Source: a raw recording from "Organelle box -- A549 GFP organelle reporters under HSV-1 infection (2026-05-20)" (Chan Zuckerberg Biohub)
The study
Live A549 human lung adenocarcinoma cells, each well carrying one GFP-tagged organelle marker, are left uninfected or given mCherry-tagged herpes simplex virus 1 (HSV-1) at MOI 3 and imaged on a spinning-disk confocal.

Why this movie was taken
It is one of 16 infected fields of well C3, part of a survey of eight organelle markers; nobody chose it for what it shows. Uninfected cells with the same marker were filmed in well D3 (9 fields). Four panels show one field: top left, GFP-tagged COG8, a Golgi apparatus marker (maximum projection, which may not span the cells' whole depth); top right, label-free phase, reconstructed from brightfield (one plane); bottom left, the virus's mCherry, which fills infected cells (one plane); bottom right, Hoechst, DNA (one plane). There are 8 frames, at 0, 3, 6, 9, 12, 15, 18 and 21 h after virus was added; 0.349 µm per pixel. Cells can move, divide or detach unseen between frames. Contrast is fixed, with gamma 0.7 for fluorescence; the brightest parts can saturate. Bleaching, drift and focus are not corrected.

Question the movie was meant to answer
Do the COG8 signal, the cells' shape and the nuclei change over 21 h after virus is added, and if so when, relative to any mCherry signal in the same cells?

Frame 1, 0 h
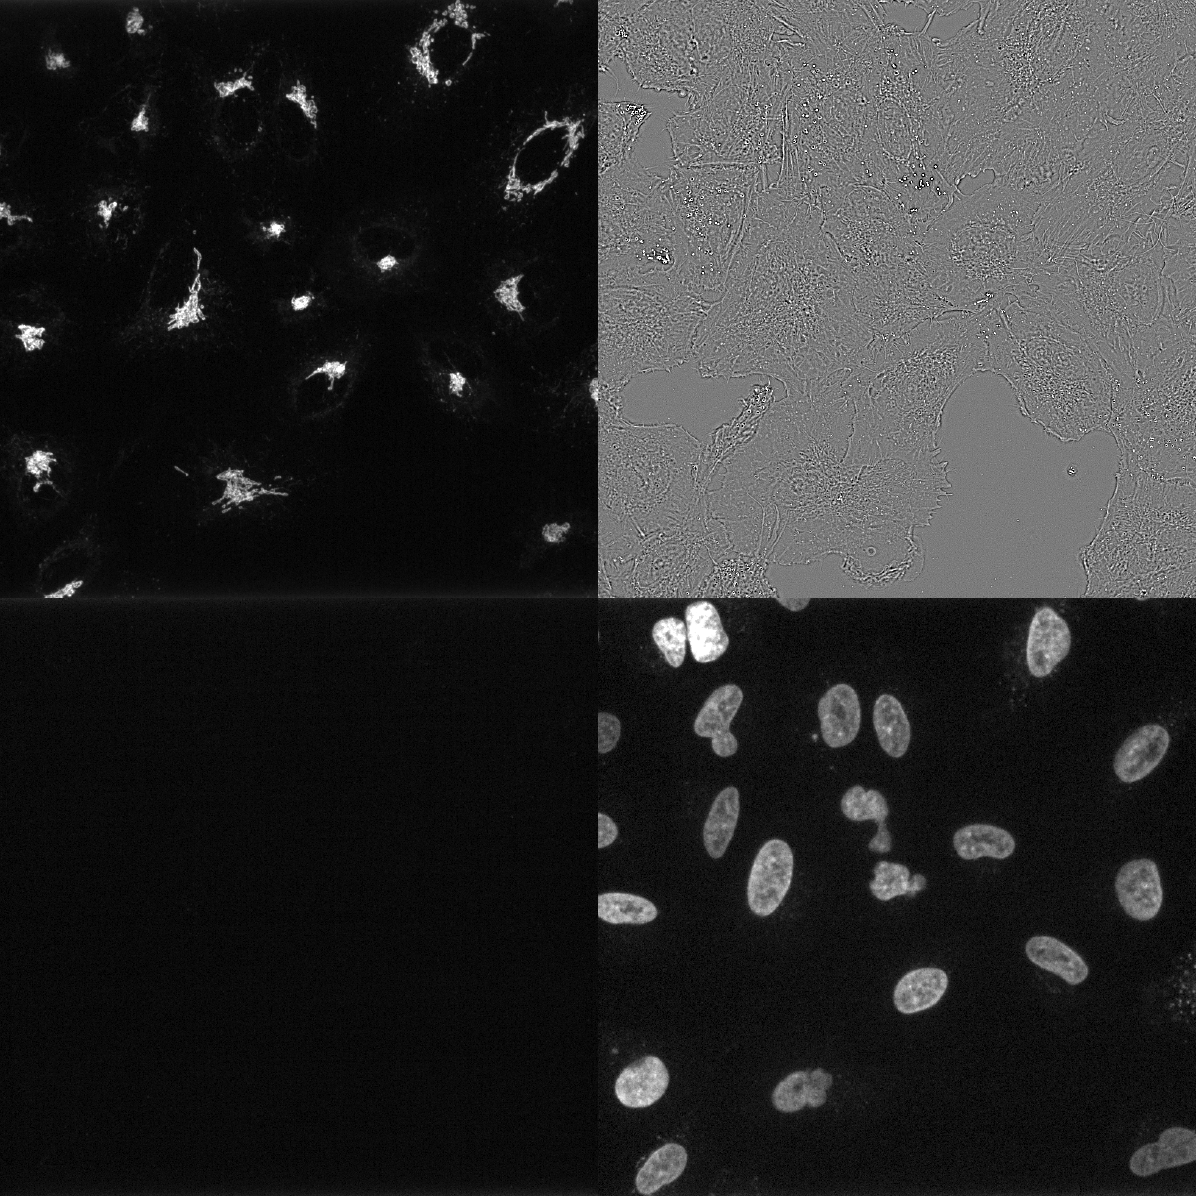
These A549 lung carcinoma cells form a flat, spread, nearly continuous sheet with a few cell-free gaps. Their GFP-tagged COG8 belongs to the COG complex, a tether on Golgi membranes that catches vesicles recycling between cisternae and so keeps glycosylation enzymes in place. COG8 therefore reports both Golgi shape and the tether's hold on the membrane. Microtubules and dynein normally gather the stacks into a ribbon beside the nucleus.

HSV-1 delivers its genome to the nucleus, where it transcribes, replicates and assembles capsids; these later acquire their envelopes from trans-Golgi and endosomal membranes. In other studies, infection fragments the Golgi and pushes host chromatin to the nuclear edge. The experiment asks whether and when that happens here, relative to mCherry, which reports viral gene expression rather than entry.

At 0 h no cell has detectable mCherry, as expected before viral protein has been made. Most cells hold COG8 in a compact juxtanuclear cluster or short ribbon, but two have Golgi wrapped around the nucleus, so that layout predates any viral effect. Most nuclei are smooth ovals with textured chromatin. Several are already lobed, probably reflecting this cancer line's nuclear irregularity, and two neighbours stain especially brightly, perhaps from higher DNA content or compaction.

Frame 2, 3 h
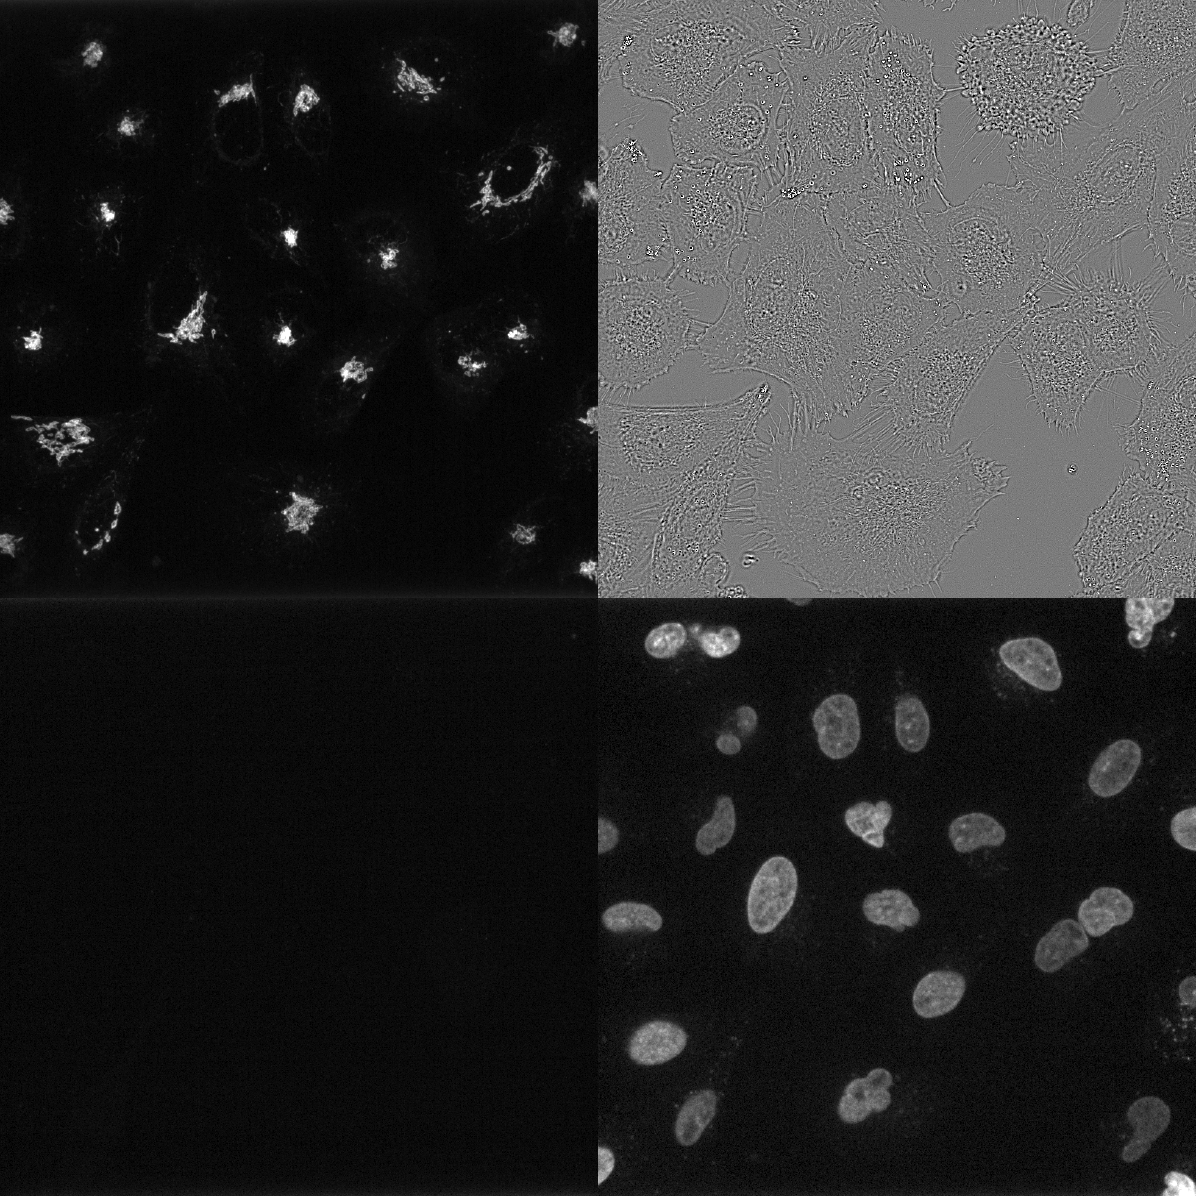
The cells are losing contact and contracting just as the first traces of viral reporter appear. Two cells carry barely detectable, cell-filling mCherry: one in the right-hand group and a narrow one at lower left. No other cell rises above background, though entry and immediate-early transcription could be under way there. Gaps have opened between once-confluent neighbours, and several cells trail fine spikes, probably retraction fibres left at adhesions as actomyosin pulls the edge in. One upper-right cell, without reporter, has drawn into a rough, blebbed disc; its nucleus remains large and uncondensed, which argues against mitosis or late apoptosis. Early infection could drive this, as could the inoculum. Two uninfected fields close their gaps over the same 3 h, so time and imaging alone do not explain it.

The Golgi is mostly intact. Most cells keep a juxtanuclear COG8 cluster, and the contracting cell's former perinuclear ring is now a loose one-sided cluster. The lower-left cell with COG8 in separate pieces around its nucleus is one of the two reporter-positive cells, so Golgi breakup and viral expression may begin together there. Chromatin shows no clear margination. The upper-left lobed nucleus appears as two small bodies, perhaps because a single plane misses their connection.

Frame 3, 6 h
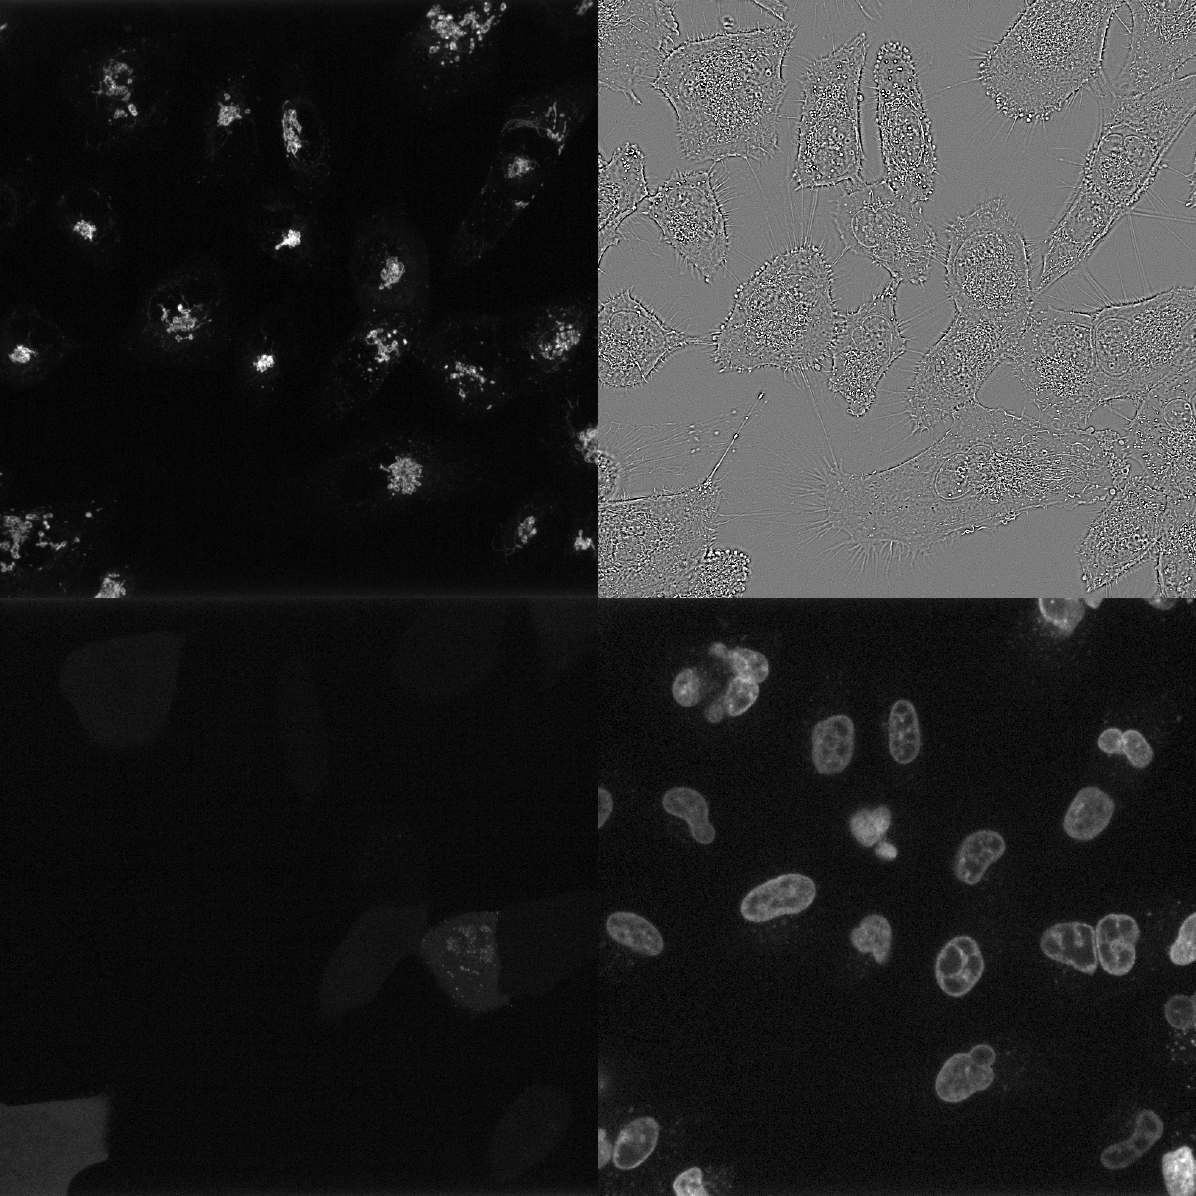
Viral gene expression is now obvious, and infected nuclei are being reorganised. mCherry has risen unevenly, strongest in the flat lower-left cell, with bright spots in one of two adjoining right-hand cells and only a faint haze in several others. That pair and the neighbour to their left, all weakly mCherry-positive, now have rounded Hoechst-poor domains, with host chromatin squeezed into rims and bridges. These are probably growing viral replication compartments. Similar dark domains appear in a few nuclei with little or no mCherry, so nuclear change may precede detectable reporter.

The Golgi is breaking up in many of the same cells: COG8 is scattered as blobs, some ring-like, in the lower-left, upper-left and upper-right cells and the right-hand group, still on membrane rather than diffuse. Several mCherry-negative cells with undivided chromatin keep compact clusters, linking dispersal to infection progress rather than to time alone.

Retraction has widened the gaps, leaving many fibres. At upper left, two cells divided by a clear border at 3 h are replaced by one cell of even mCherry, with several nuclear bodies around a shared Golgi area; they have probably fused, although overlap is possible. The blebbed upper-right cell has probably re-spread with faint mCherry, further evidence against early death.

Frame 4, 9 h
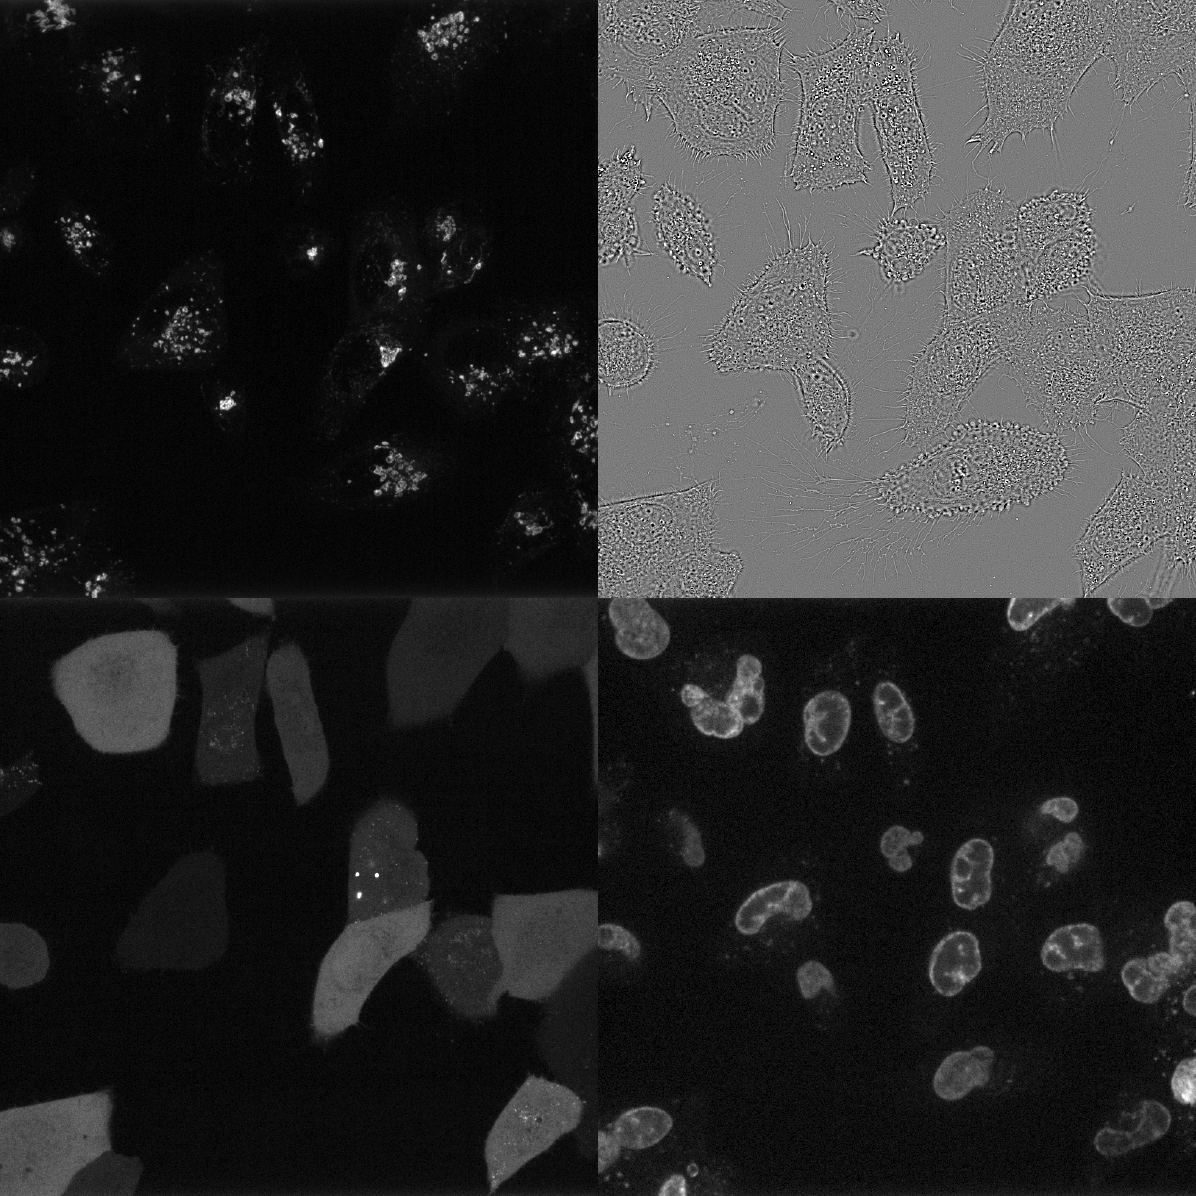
Viral gene expression now runs across most of the population: mCherry fills most cells, and those hazy at 6 h, such as the upper-left cell and the elongated central one, are among the brightest. Cells differ widely in level, probably reflecting different infection start times and genome doses. The few intense spots in one central cell may be aggregated or vesicle-trapped reporter.

Many mCherry-positive nuclei, including the upper-middle pair, now hold chromatin as a bright rim and strands around Hoechst-poor interiors, consistent with expanding replication compartments.

COG8 has broken into puncta in more cells, including a weakly positive central-left cell and a left-hand cell whose mCherry is at the limit of detection. The large lower cell has no detectable mCherry, yet its dense COG8 cluster has opened into separate, often ring-like bodies, the clearest case of Golgi change before visible reporter. Conversely, the bright elongated cell has a compact juxtanuclear cluster, tighter than at 6 h. This weakens my earlier link: dispersal does not simply track reporter level. Two small mCherry-negative cells keep compact clusters.

Retraction also lacks a strict link to reporter: the reporter-negative lower cell has pulled inward, leaving long fibres.

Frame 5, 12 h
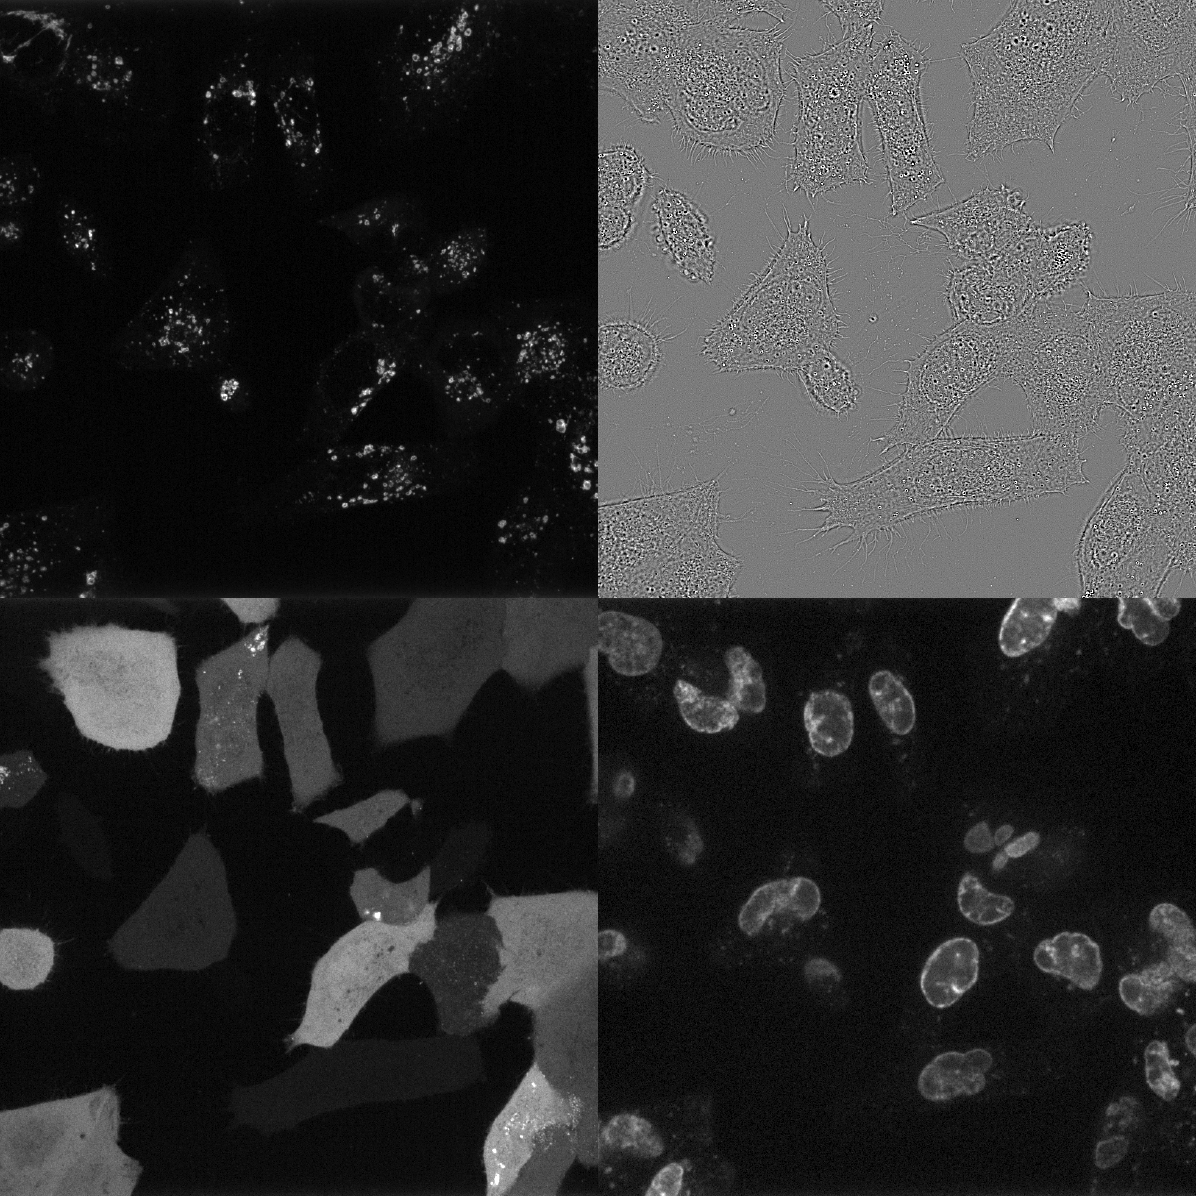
Infection keeps advancing, and cells that lagged are now joining. The large lower cell has gone from pulled-in to elongated and spread, so its retraction was reversible. It now carries faint mCherry, while its already loosened COG8 has broken into puncta along the cell: Golgi change came before detectable reporter there. The small left-hand cell with scattered COG8 is now clearly, though faintly, positive.

Other cells show the opposite order. The upper-left corner cell has a trace of mCherry but still a long perinuclear COG8 strand and evenly textured chromatin, and a small cell beside the triangular one has a weaker trace but still a tight cluster. The bright elongated cell's compact cluster is only now stretching into separate pieces. Several cells' COG8 bodies remain ring-like, perhaps swollen or curled Golgi that still holds the tether.

Chromatin rims persist, and the elongated cell's nucleus looks larger and emptier, fitting growing replication compartments. The central spotted cell now appears as two separated areas of nearly equal mCherry. They are probably parts of one cell, because small reporter-poor neighbours lie across the imaging plane between them. Several small Hoechst bodies lie in this overlap and probably include those neighbours' lobed nuclei, so they are not good evidence of fragmentation.

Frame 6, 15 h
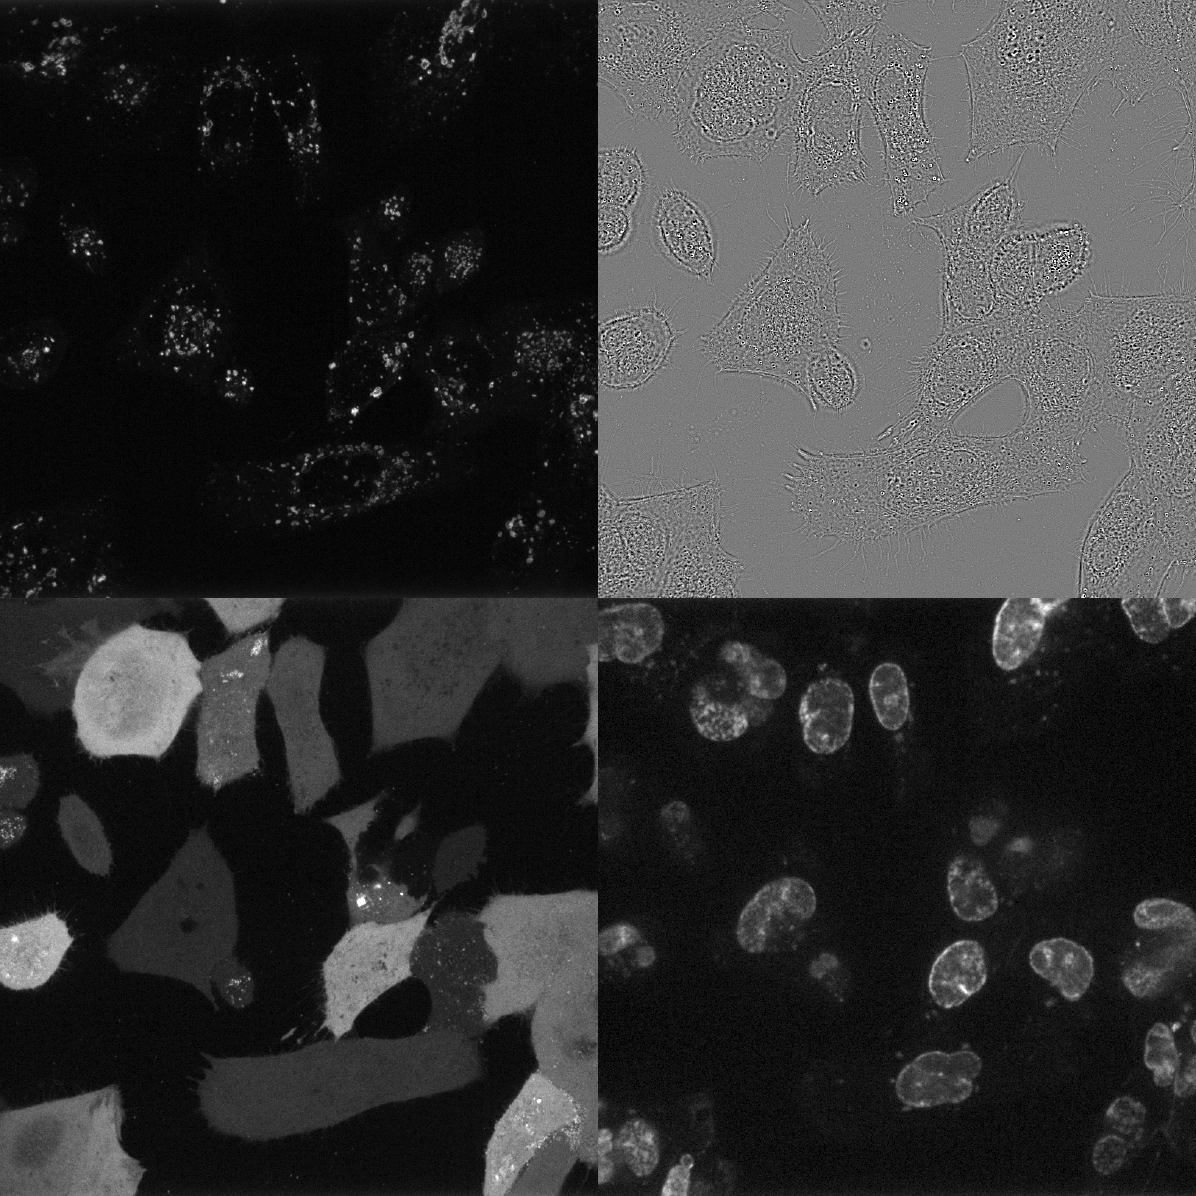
The slowest cells are now clearly expressing viral reporter, and their Golgi broke up after its first traces. The upper-left corner cell, barely positive at 12 h, is much brighter, and its long perinuclear COG8 strand has become short clumps. The small cell touching the triangular one has lost its tight cluster to loose puncta; its mCherry is a diffuse fill with bright granules, so at least some is probably made there. In both, detectable reporter preceded dispersal, the reverse of the large lower cell.

In the elongated bright cell, COG8 is now mostly small puncta, with a few bright remnants. Puncta look finer and dimmer across the field, fitting further vesiculation. COG8 dims much less in uninfected cells imaged for the same time, so bleaching is a minor contributor.

Adhesion keeps remodelling in both directions: the elongated cell has shortened, leaving mCherry-filled fragments, while the large lower cell has broadened its front. The bright upper-left cell has become rounder without losing area, and its chromatin is mottled around darker areas. In the central group, the spotted cell's oval nucleus has coarse, speckled chromatin, while the small Hoechst bodies among its overlapping neighbours have faded or left the plane.

